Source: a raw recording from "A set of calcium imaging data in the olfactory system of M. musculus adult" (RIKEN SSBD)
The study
In vivo two-photon GCaMP imaging at several stages of the adult mouse olfactory system, comparing activity during nasal airflow (natural breathing, artificial sniffing or continuous flow) and during odors at several dilutions.

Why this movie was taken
It is one recording of a series using benzaldehyde/ethyl hexanoate mixtures under periodic or continuous airflow. Here the mixture is 'BZehx' 1:10000 (read from the file label; proportions unknown) with periodic airflow, one artificial sniff per 0.6 s (inferred). The imaged structures are inferred to be mitral/tufted cell dendrites in olfactory bulb glomeruli; nothing is labelled in the frames. GCaMP (variant not recorded) brightens when calcium rises. Both panels show the same 509 x 24 µm strip, 0.66 µm per displayed pixel. Top: gray fluorescence, fixed contrast, lightly smoothed. Bottom: blurred dF/F against the 41-46 s mean: black no change, red +30%, yellow +80%, white +150% or more, blue -25%, cyan -50%. 188 frames, 0.106 s apart, each the mean of 3 scans, cover 41.0-60.8 s of a 315 s recording. No stimulus or breathing trace exists; first odor onset (of six) at about 48 s is inferred from signal timing in sampled trials of the series. Motion, bleaching and detector offset are uncorrected.

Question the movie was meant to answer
Does fluorescence change along the strip during periodic airflow and around the inferred odor time, and if so where, when and in which direction?

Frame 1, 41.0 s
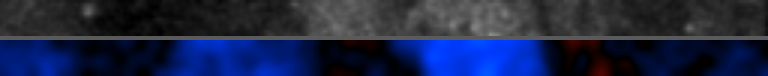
The strip probably crosses several glomeruli, the neuropil balls where axons of olfactory sensory neurons expressing one receptor type release glutamate onto the dendrites of mitral and tufted cells. Depolarisation and spiking let calcium into those dendrites, where GCaMP reports it, while periglomerular and short-axon interneurons limit the drive. In other work, airflow alone can engage this circuit, because many sensory neurons respond to mechanical pressure as well as odorants, so glomeruli can cycle with each sniff. The experiment asks how a dilute benzaldehyde/ethyl hexanoate mixture adds to, or disrupts, that rhythm from about 48 s.

Now, before the inferred odor, the glomeruli are not in one common state. Two neighbouring domains have the highest resting fluorescence, which may reflect denser GCaMP-filled dendrites as much as higher calcium. One of them, roughly 80-100 µm across and so glomerulus-sized, sits at least 25% below its own 41-46 s mean, whereas the other is near its mean. Dimmer tissue on the far side of that second domain is modestly low, and a small patch beside the strongly low domain is slightly raised.

The low domain is probably caught in a trough between airflow-driven calcium peaks, but slower spontaneous activity or tissue motion could also explain a single frame.

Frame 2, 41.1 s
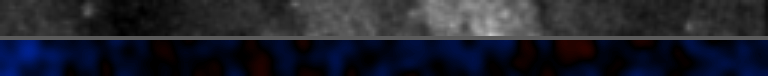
Calcium probably surged through the mitral and tufted cell dendrites of the strongly low glomerulus-sized domain. Within a single 0.1 s step, the domain climbs from about 25% below its mean to roughly at it. It was already slightly brighter than its neighbour, and now clearly outshines it. The rise fills the domain and stops near its borders, as expected if one set of sensory axons excites many dendrites together. In other work, glutamate spillover and electrical coupling also help synchronise sister cells within a glomerulus.

The bright neighbouring domain stays near its mean, so the rise is not a strip-wide brightness change. A bright spot in the recovering domain holds its position, making sideways motion less likely, though a local focus shift remains possible. The dim tissue beyond the neighbour also returns toward its mean, but less strongly.

This supports the earlier trough reading. The speed suits sniff-locked drive, but one rise cannot show that it repeats every 0.6 s.

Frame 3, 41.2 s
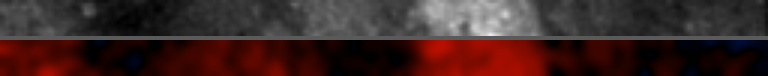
Calcium keeps building in the dendrites of the same glomerulus-sized domain, which climbs from about its mean, or slightly below, to roughly 20% above it. Over two steps (about 0.2 s) the domain has gone from trough to clearly raised, so the surge outlasts one frame. Because GCaMP lags and smooths calcium, the underlying mitral/tufted burst was probably briefer than this rise.

The rise again fills the domain and ends sharply at its borders, while bright spots inside and elsewhere hold position. This favours shared sensory input to one glomerulus over sideways motion, though a focus shift is not excluded.

Tissue at the far end, beyond the bright neighbour, also moves from modestly low to modestly raised, by about 12%, and the dim region between the two rises to about 9%. The part of the neighbour nearest the active domain stays near its mean. Several glomeruli may therefore share airflow drive but differ in strength, perhaps through receptor sensitivity or local inhibition. A small strip-wide brightness offset could contribute to the weakest gains.

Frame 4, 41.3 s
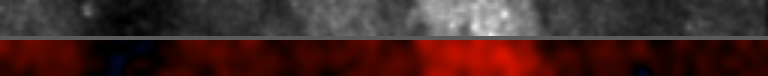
The active glomerulus-sized domain is probably nearing its calcium peak. Its dendrites gain only a little more, to about +22%, after climbing roughly 20 percentage points in each of the two previous steps. Excitation of the mitral/tufted dendrites has probably weakened or ended, with calcium extrusion and GCaMP's lag rounding the crest; feedback inhibition from periglomerular cells could help, but is not visible here.

The part of the bright neighbour nearest this domain, which had stayed at its mean, now becomes weakly raised, as does the dimmer tissue on the other side. The far end, which had already risen, gains nothing and may ease slightly, while a patch beside it stays slightly low. That unevenness argues against a uniform brightness offset. Glomeruli may therefore reach threshold at different moments of one airflow cycle, but out-of-focus light from the active domain or frame noise could explain such small, single-step gains.

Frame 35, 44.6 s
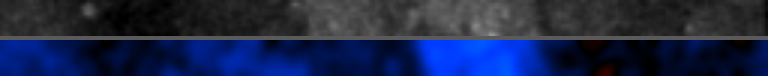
The mitral/tufted dendrites of the active glomerulus-sized domain are now cycling steadily, and are back in a calcium trough. Since 41.3 s they have crested five more times, at intervals of about 0.6 s, each time reaching roughly 15-20% above their mean and then falling to 20-25% below it. The latest fall took about 0.3 s, from roughly +18%, as if excitation had stopped and pumps were clearing calcium faster than GCaMP could hide. This regularity matches the inferred sniff period and supports airflow locking, though no airflow trace exists to prove it. "Below mean" need not signify inhibition, because the reference averages peaks and troughs.

Bright spots persist in place inside the dimmed domain, which argues against sideways motion, though not a focus shift.

The bright neighbour and far end also fall modestly low, whereas dim tissue on the opposite side stays near its mean after lagging slightly raised. The glomeruli therefore probably differ in sniff-coupling strength, and perhaps phase. Nothing here suggests lasting drift before the inferred odor.

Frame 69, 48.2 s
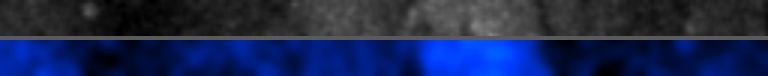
The airflow rhythm persists, with no clear odor effect yet at the inferred onset. The mitral/tufted dendrites of the active glomerulus-sized domain have completed six more cycles and are in another calcium trough, about 26% below their mean, essentially as deep as at 41.0 and 44.6 s. Their latest fall, from about +19%, took about 0.3 s; with the similar 0.3 s rise seen earlier, this fits a 0.6 s sniff-locked cycle in which excitation pauses and calcium is cleared between sniffs.

The dim tissue beside this domain was still raised, by roughly 9%, when the active domain had already dropped near its mean, and only then settled to slightly below baseline. That repeated lag makes a real phase difference likelier than the spillover light or noise suggested at 41.3 s, perhaps from slower receptor input or different inhibition. The far end fell early, and the bright neighbour cycles only weakly.

Odor may not yet have reached the epithelium, or its drive may await the next sniff.

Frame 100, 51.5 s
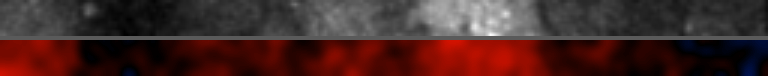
The odor has come and gone, and it drove neighbouring glomeruli in opposite directions. From about 48.8 s calcium surged in the dendrites of the far end, the bright neighbour and the dim tissue beside the active domain. Within 0.2-0.3 s these rose from near baseline to about 120-145% above their means, far beyond any sniff peak. They dipped at about 49.4 s, peaked again at 49.6-49.7 s and decayed from 49.8 s, as if odor arrived in two pulses or sniffs. Sensory axons in these glomeruli probably bind the mixture well.

Over the same period the active glomerulus was suppressed. Its mitral/tufted dendrites sank to about 43% below their mean, deeper than any sniff trough, and lost two crests. The border with its excited neighbours stayed sharp, and light spilling from them would have hidden the drop, not caused it. Meanwhile the dim region between the far end and the bright neighbour kept its 0.6 s cycle, with a weakened first crest, so airflow had not stopped. Inhibition spreading from excited glomeruli is a good candidate; in other work suppression of mitral/tufted glomeruli grows with excitation in the same field (PMC11908152). Loss of sensory input would look the same here.

The active glomerulus was back at a normal crest by about 50.3 s and is cresting again now, at about +21%. The dim tissue beside it is still up by about 7%, even through one recent trough, which is probably the tail of its odor response.

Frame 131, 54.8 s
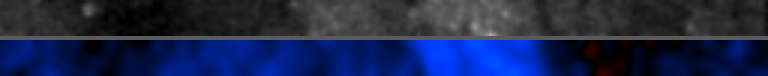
The active glomerulus has fully recovered its airflow rhythm after the odor. Its mitral/tufted dendrites crested at about +18 to +23% every 0.6 s, and are now in another calcium trough, about 24% below their mean, after falling in about 0.3 s from +21%. The trough at 48.2 s came 6.6 s earlier, or eleven 0.6 s cycles, so the dendrites came out of the suppression in step with the sniff clock they had before it. Amplitude and baseline are almost unchanged, so the odor left no lasting depression and no strong rebound here.

The excited glomeruli settled more slowly. The bright neighbour averaged about 4-5% above its mean over the sniffs around 52-53 s, and is now modestly low, at -10%. The dim tissue beside the active domain stayed 3-5% above baseline on average, then lagged the latest crest and settled near its mean. Slow calcium clearance or lingering odor could explain such small residues, though drift of this size also occurs before the odor.

The dim region between the far end and the bright neighbour reached about +13% at the latest crest, an ordinary peak for it, before dropping modestly low. It is probably another, less strongly coupled glomerulus that the mixture barely drives.

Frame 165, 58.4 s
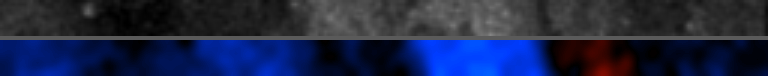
Six sniff periods later, the mitral/tufted dendrites of the active glomerulus-sized domain are back in the same calcium trough, about 25% below their mean, after falling from about +18% in roughly 0.3 s. The rhythm therefore persists nearly 10 s after the odor response began, with no further suppression in this domain.

Other glomeruli vary more from sniff to sniff. The bright neighbour flared once to about +20% at 56.9 s, twice its usual sniff peak, and was back at baseline within about 0.2 s while the active domain cycled normally. The far end reached about +23% at the latest crest. A patch about 50 µm wide in the dim tissue beside the active domain climbs to roughly +15-20% while that domain is already below its mean, then stays raised, by up to about 9%, in the trough. Light spilling from the dimming domain cannot explain that opposite course, so these dendrites probably receive later or slower drive.

Renewed odor drive is an unlikely cause: the odor response was more than ten times larger in the bright neighbour and dim tissue than these crests, arrived in all the excited glomeruli together, and had faded about 8 s earlier. Uneven sensory input from one sniff to the next, or shifting inhibition, fits better.

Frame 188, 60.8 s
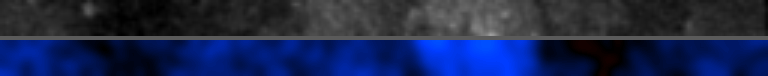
The airflow rhythm holds to the end, about 12 s after the odor response began. Four sniff periods on, mitral/tufted dendrites of the active glomerulus-sized domain are again about 23% below their mean. They fell from roughly +16% in 0.3 s, steeply at first and then more slowly, as expected when sensory drive stops and calcium clearance, smoothed by GCaMP unbinding, runs down.

The dim patch beside it again runs late: it is up by at most about 7% while the active domain drops below its mean, then fades to baseline. This favours a phase lag that varies between sniffs. The dim region between the far end and the bright neighbour peaks close to the active domain but falls below its mean slightly sooner.

The bright neighbour is modestly low again, and average fluorescence in most of the strip now sits about 2-5% below its pre-odor level, with slightly smaller crests in the active domain. Bleaching or a slow change in drive could do this. No odor response remains: both the excitation of the neighbours and the suppression of this glomerulus were brief, and the sniff rhythm has outlasted them.

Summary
Olfactory sensory axons excite mitral/tufted dendrites within glomeruli, calcium enters, and GCaMP reports it, while local interneurons restrain the response. Here one domain about 80 µm across, probably a glomerulus, cycled strongly at the artificial sniff period. Its dendrites rose from about 25% below mean at 41.0 s to about 20% above it at 41.2 s, and repeated this every 0.6 s. Neighbouring tissue cycled more weakly, some of it later. In companion recordings of the same field under continuous airflow this cycle is absent, which supports airflow as its source; in other work, artificial sniffing or steady airflow alone activates sensory axons in about half of glomeruli (PMC13116878).

From about 48.8 to 50.1 s the strip split into opposite odor responses. The far end, the bright neighbour and the dim tissue beside the cycling glomerulus rose to about 120-145% above their means, in two peaks at about 49.05 and 49.6-49.7 s. The cycling glomerulus instead fell to about -43%, deeper than any sniff trough, and lost two crests. It was cresting normally again by about 50.3 s, and its rhythm continued to 60.8 s with similar amplitude and unchanged timing.

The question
The movie answers this well for one trial. Fluorescence changes along the strip with every sniff, strongest in one glomerulus and weaker elsewhere. The odor response starts at about 48.8 s, somewhat after the inferred 48 s. It is upward at the far end (about 50 µm), in the bright neighbour (about 90 µm) and in the whole 150 µm beyond the cycling glomerulus. It is downward in the cycling glomerulus. The dim region between the far end and the bright neighbour was hardly driven and kept its sniff rhythm, with a weakened first crest. The excitation had mostly faded by 50.6 s, with a small tail beside the cycling glomerulus.

Stopped airflow does not explain the suppression, because the dim region kept cycling. Sideways motion does not either, because tissue borders held their place. A companion trial with the mixture labelled in the other order gave nearly the same pattern, and under continuous airflow the same glomerulus dropped by about 20% as its neighbours rose. The odor is therefore the likely cause, although its timing was not recorded.

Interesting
1. One glomerulus is silenced while its neighbours are strongly excited, and it falls below its own sniff trough. Troughs therefore probably retain activity that the mixture removes. Lateral inhibition from the excited glomeruli is a good candidate, since suppression of mitral/tufted glomeruli scales with excitation in other work (PMC11908152). Presynaptic inhibition or block at the receptor remain possible; antagonism between odorants is common in sensory neurons (PMC7335155). The opposition is clear, the mechanism a guess. Test with sensory-axon imaging, single components and GABA-receptor blockers.

2. Crests before and after the suppression, near 48.5 and 50.3 s, are about 1.8 s apart, or three sniffs, and the active glomerulus shows no obvious rebound. The sniff clock continued while its effect on this glomerulus was blocked. The two odor peaks are not necessarily two sniffs, because continuous-airflow trials also show two peaks, about 0.65 s apart, so odor delivery may itself be pulsed. Under continuous airflow the glomerulus did overshoot briefly, by about 15-20%. Confidence is moderate. Test by changing sniff rate and odor duration with a pressure sensor.

3. Glomeruli follow the sniff at different phases. The far end and the dim region beside the bright neighbour lead the active domain by about 15-20 ms, while the bright neighbour lags by about 40 ms and the dim tissue beyond it by roughly 40-150 ms. A patch there sometimes stays raised in a trough, as at 58.4 s. Slower input or different inhibition could cause this. Confidence is moderate for the lags, which are at or below the frame interval, and low for their cause. Test with sniff-triggered averages, faster imaging and glomerular mapping.

